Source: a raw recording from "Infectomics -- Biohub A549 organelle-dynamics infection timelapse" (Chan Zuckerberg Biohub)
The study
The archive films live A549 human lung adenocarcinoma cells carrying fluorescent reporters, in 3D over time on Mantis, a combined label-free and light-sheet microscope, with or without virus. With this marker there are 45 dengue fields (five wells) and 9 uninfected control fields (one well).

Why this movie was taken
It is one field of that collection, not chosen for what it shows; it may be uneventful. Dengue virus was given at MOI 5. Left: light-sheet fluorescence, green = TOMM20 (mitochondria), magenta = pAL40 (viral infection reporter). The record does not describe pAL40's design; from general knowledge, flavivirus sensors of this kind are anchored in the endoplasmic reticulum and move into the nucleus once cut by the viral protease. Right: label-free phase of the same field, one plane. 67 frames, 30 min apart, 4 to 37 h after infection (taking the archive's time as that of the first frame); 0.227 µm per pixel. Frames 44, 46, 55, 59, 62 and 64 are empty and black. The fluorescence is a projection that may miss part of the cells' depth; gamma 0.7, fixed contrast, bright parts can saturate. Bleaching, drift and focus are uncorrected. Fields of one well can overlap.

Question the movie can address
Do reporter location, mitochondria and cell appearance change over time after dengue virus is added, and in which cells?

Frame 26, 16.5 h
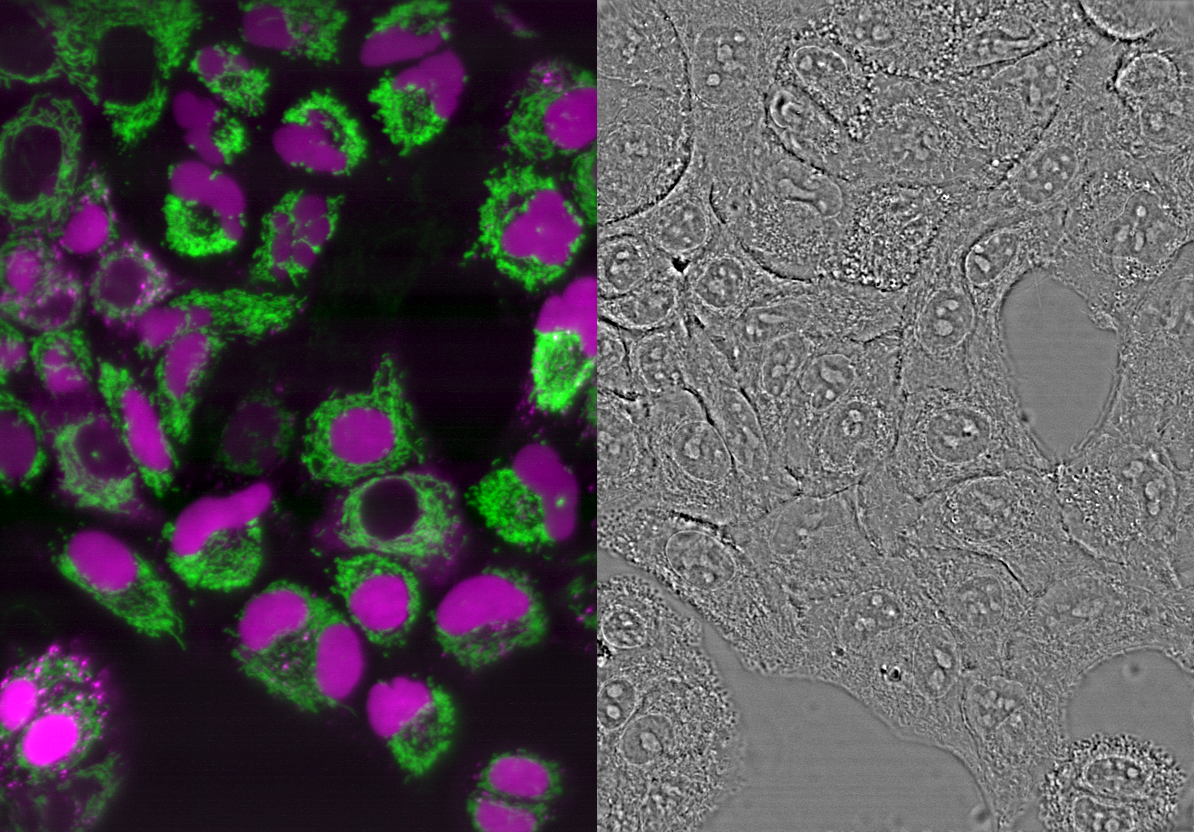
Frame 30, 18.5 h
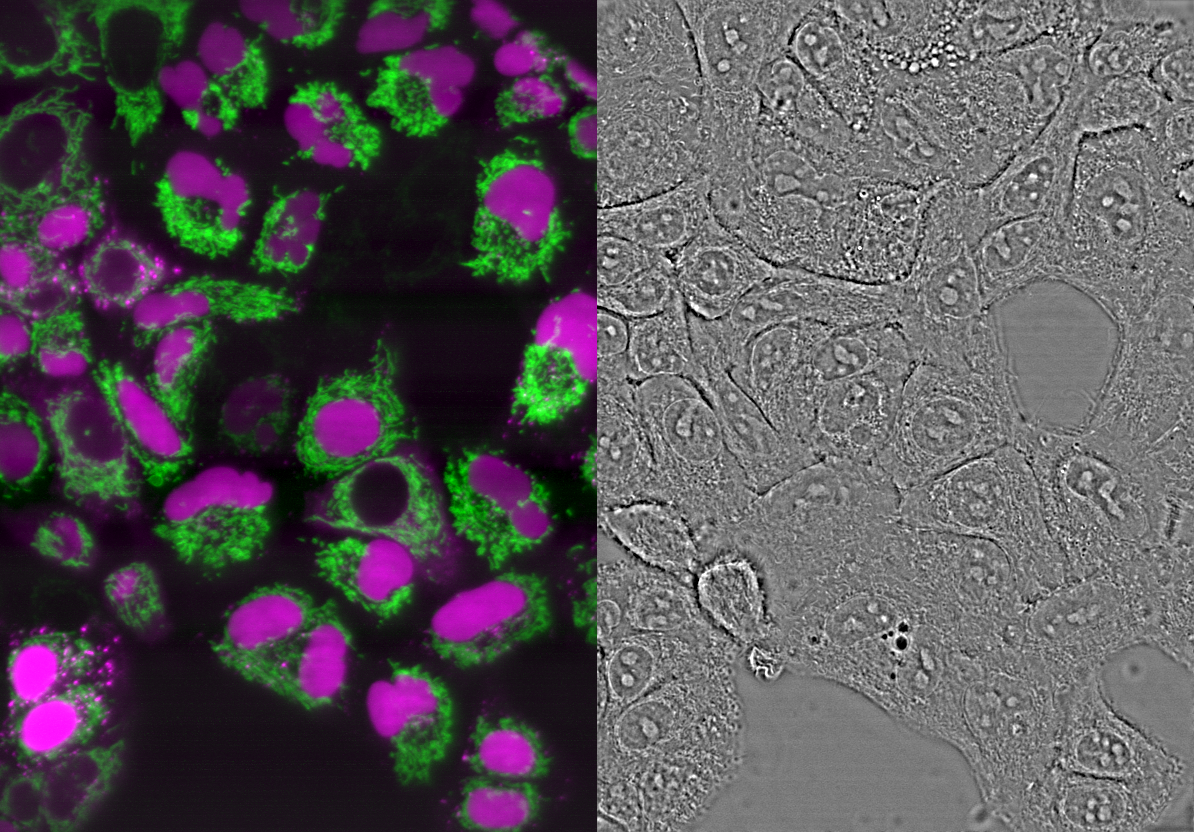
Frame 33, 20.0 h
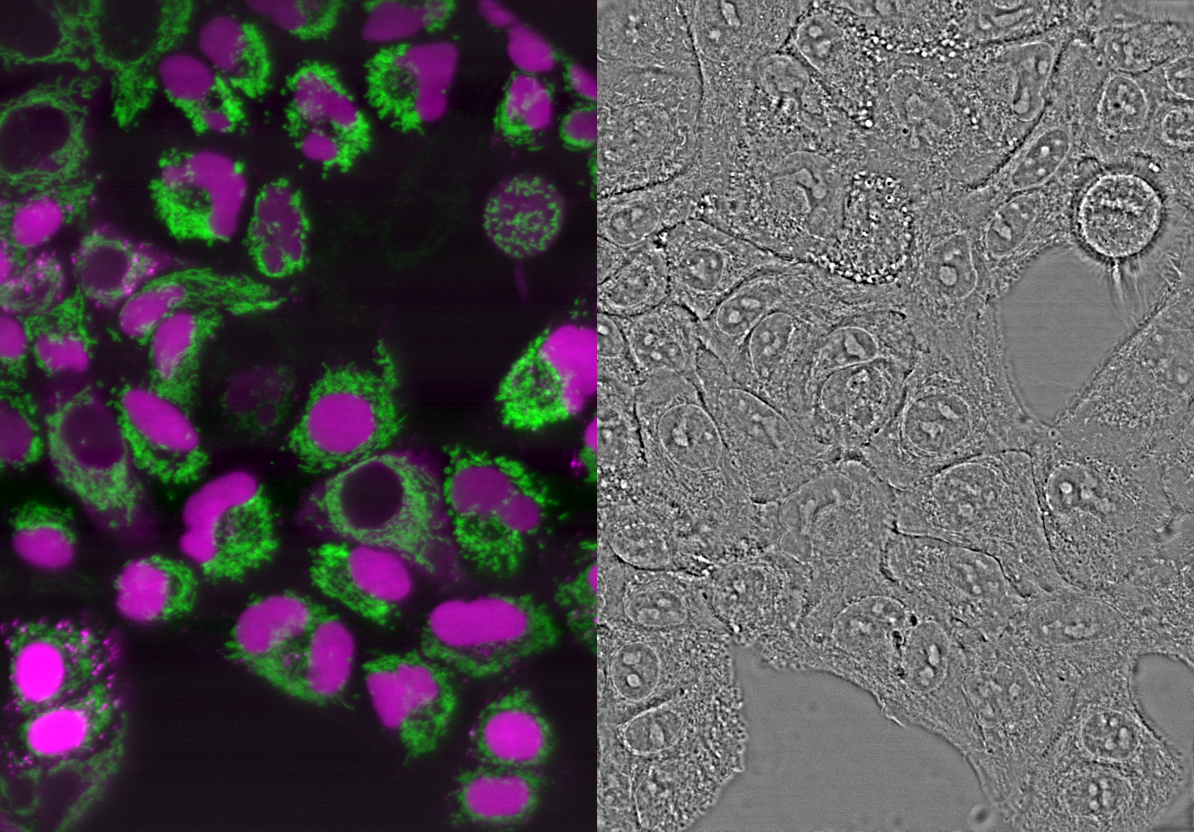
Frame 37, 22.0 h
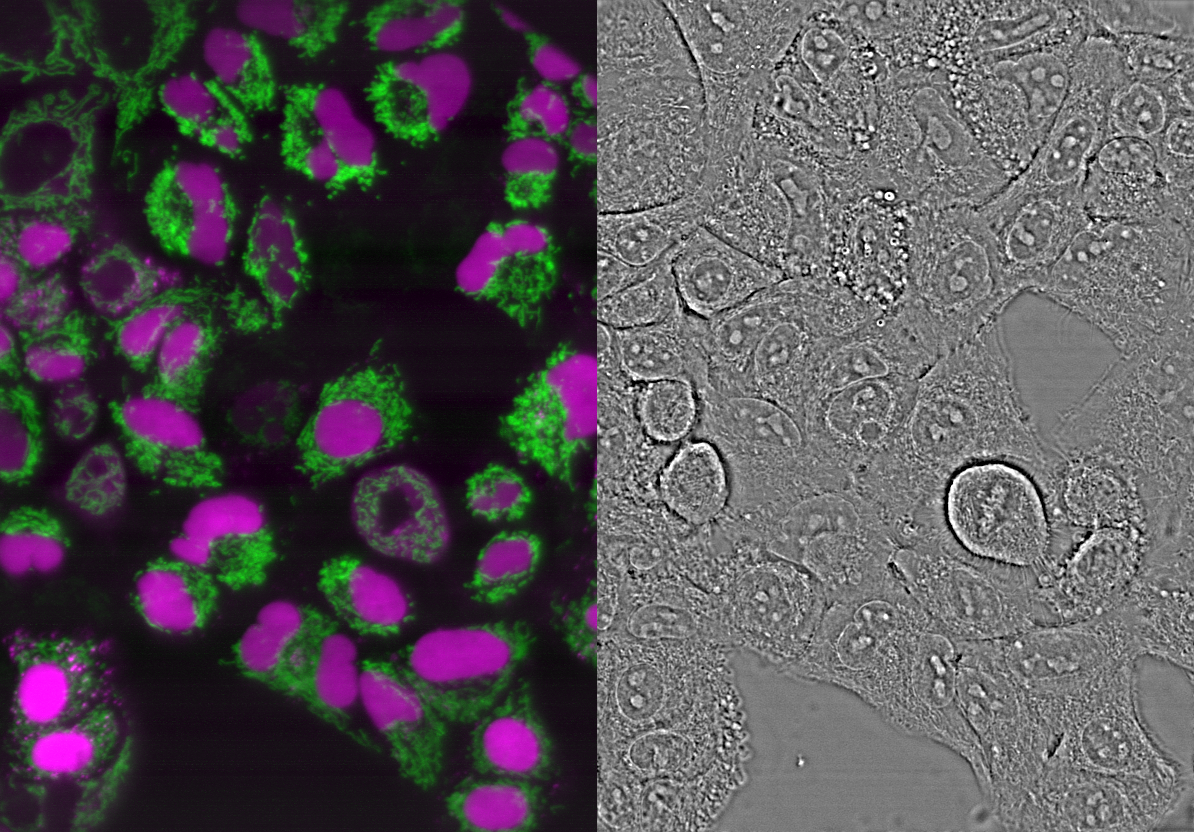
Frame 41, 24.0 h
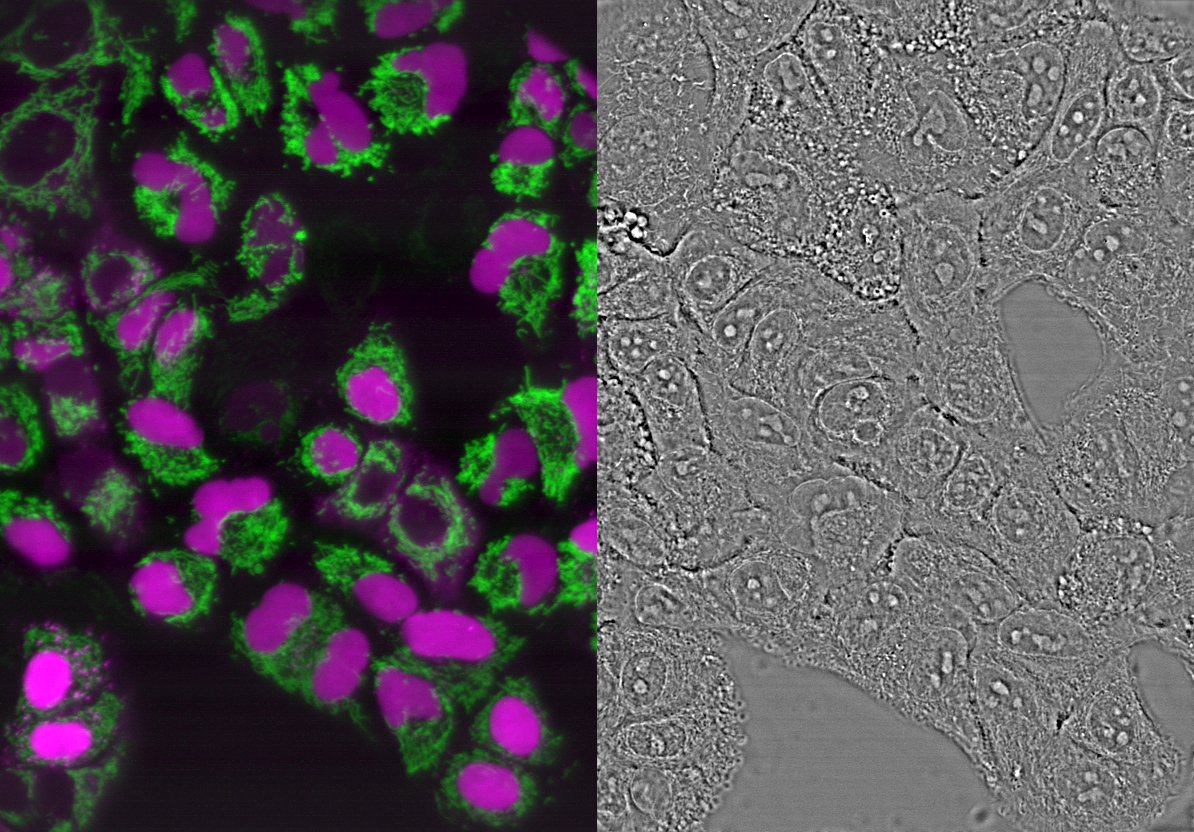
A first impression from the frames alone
Mitochondria form a shell or whorl around a hollow compartment that sits in the nuclear indentation. Seen: several bent nuclei do not simply abut a mitochondrial mass. TOMM20 forms a ring around a mitochondria-poor centre facing the concave side of the nucleus. At the right edge at about 18-19 h pale pAL40 specks lie in that centre. At 34-37 h the left-of-centre cell has thread-like mitochondria curled concentrically under its crescent nucleus. Dark-nucleus cells instead ring the nucleus itself. Inference: the indenting object may be an unlabelled body that excludes mitochondria, such as a merged ER replication compartment, a vimentin-caged region or an enlarged centrosome/Golgi zone. Mitochondria would then outline it rather than push the nucleus.

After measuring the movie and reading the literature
Mitochondria ring a clearing beside dengue-positive nuclei
In three dengue-infected fields mitochondria formed a ring around an unlabelled zone, usually next to an infection-reporter-positive nucleus, 33 times in 9 images against 10 in 9 uninfected images; what fills the zone was not tested, though a known viral factory or an ordinary clearing around the cell centre would both fit.

What cannot be said comes first. Nothing here labels ER, viral RNA, Golgi or centrosome, and there is no z-stack, so the content of the 'hollow' and any push on the nucleus are untested. A projection that misses part of the depth could draw a ring where no hollow volume exists. And the rings are not absent from uninfected cells.

What is seen: in some dengue-positive cells TOMM20 rings a dim zone beside a bent nucleus. Of the three named cells, one is a clear ring (frames 41-49; at frame 43 core 0.26 of rim, about 6 um across). One is only thinned in the middle (0.56 at frame 31), fills in by frame 37 and is probably ringed again at frame 43. One winds its mitochondria into a true concentric whorl by frame 67, but with a narrow centre, so it is not a hollow shell. Phase shows granular cytoplasm, no vacuole; pAL40 specks in the right-edge core also occur outside it.

I scored shuffled ring candidates from TOMM20 and phase only. Rings: 33 in nine dengue images of three fields, 10 in nine control images of three fields, or roughly 22 against 7 separate sites. Counting weak rings, 43 against 23. Deep rings separated the groups in round 1 (14 of 21 against 0 of 3) but not in round 2 (2 of 12 against 2 of 7), with a cut-off chosen afterwards. Thirty-one of 33 dengue rings lie within 8 um of a positive nucleus, without a chance level. All controls share one well, one person scored, cells per image were not counted, and texture may partly unblind. Across 888 dengue cell-frames only 25-36% are core-depleted, and depletion follows nuclear concavity weakly (r 0.20-0.24); it rises with time in the main field only. So rings are more frequent in these dengue fields, but the link with the nuclear dent is weak.

The nearest paper opened, PMC8699624, describes a doughnut-shaped ER compartment around the centrosome beside a bean-shaped nucleus in Zika infection, and a similar compartment for DENV-2, mature only at 48 h. PMC13288479 reports, in A549 cells, replication vesicles at the centrosome inside a vimentin cage, and mitochondria condensing onto them in West Nile infection. A replication compartment outlined by mitochondria is therefore plausible (about 55%, inference), and an ordinary centrosome/Golgi clearing is a serious rival (about 35%). Ten abstract searches found no mitochondrial ring around it in living dengue-infected cells, which is weak evidence of absence. What is left as new is that live view. The record itself reports nothing.

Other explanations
(a) Ordinary centrosome/Golgi clearing, more visible because mitochondria gather on one side of the nucleus: about 35%. For: 10 control rings, two of them deep (0.34-0.35); weak link to concavity. Against: about three times fewer rings in 9 control images. (b) Projection or section effect in compact cells: about 7%. A projection that misses part of the depth, or mitochondria draped over a thick mound, could make a ring without any hollow volume; persistence over frames 41-49 argues only against noise. Cannot be excluded without z. (c) Vimentin/aggresome cage without replication membranes: about 3%, overlaps with the main explanation (PMC13288479). (d) Dark nuclei taken for clearings: explains perhaps the 2 of 33 hits far from a positive nucleus and possibly some control hits; not the named cells. Saturation: green at 255 in 0.25% or less of pixels in frames 1, 29, 60, so not the cause.

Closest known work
Nearest: PMC8699624 (opened, passages read): ZIKV forms a toroidal ER viroplasm around the centrosome and the nucleus is distorted to a concave bean shape; DENV-2 forms similar viroplasms, mature at 48 h. Same: juxtanuclear body with nuclear dent. Differs: fixed SNB19 cells, ER/Env labels; no mitochondrial data in the passages returned. PMC13288479 (opened, passages): WNV/ZIKV replication vesicles in A549 gather at the MTOC inside a vimentin cage; in WNV-infected cells mitochondria condense and colocalise with them by 30 hpi. Differs: overlap rather than ring; fixed; not dengue. PMC13517270 (opened, passages): ZIKV compartment toroidal 96% of the time; no mitochondria in passages returned. PMC10754076 (opened, passages): flavivirus ER gathers live into perinuclear compartments of 50-300 um2; ER, not mitochondria. PMC9640912 (opened, passages): live DENV reporter with rising perinuclear ER signal; no mitochondrial data. PMC12302250 (opened, passages): perinuclear mitochondrial clustering with nuclear deformation, drug-treated bladder cells, no virus. PMC12968617 (abstract only): vimentin cage in DENV/ZIKV. Left as new: a live view of mitochondria ringing a clearing in dengue-positive A549 cells, identity of the clearing unknown.

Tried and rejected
Core/shell ratio by nearest positive nucleus: dengue only, because control nuclei are unlabelled. Ring detector without review: 95-150 candidates in every field, dengue and control alike, mostly nuclei and gaps; the restricted candidates did not separate the groups either (round 1: 73 in 6 dengue against 61 in 4 control images; round 2: 50 in 3 against 64 in 5), so the difference rests on the blind scoring. Automatic time course in two tracked cells jumped to gaps and box edges, not used. Radial profile for the A4 example failed (centre inside a masked nucleus). Size against time since pAL40 onset: not measured. Frame 30 was detected but not scored.

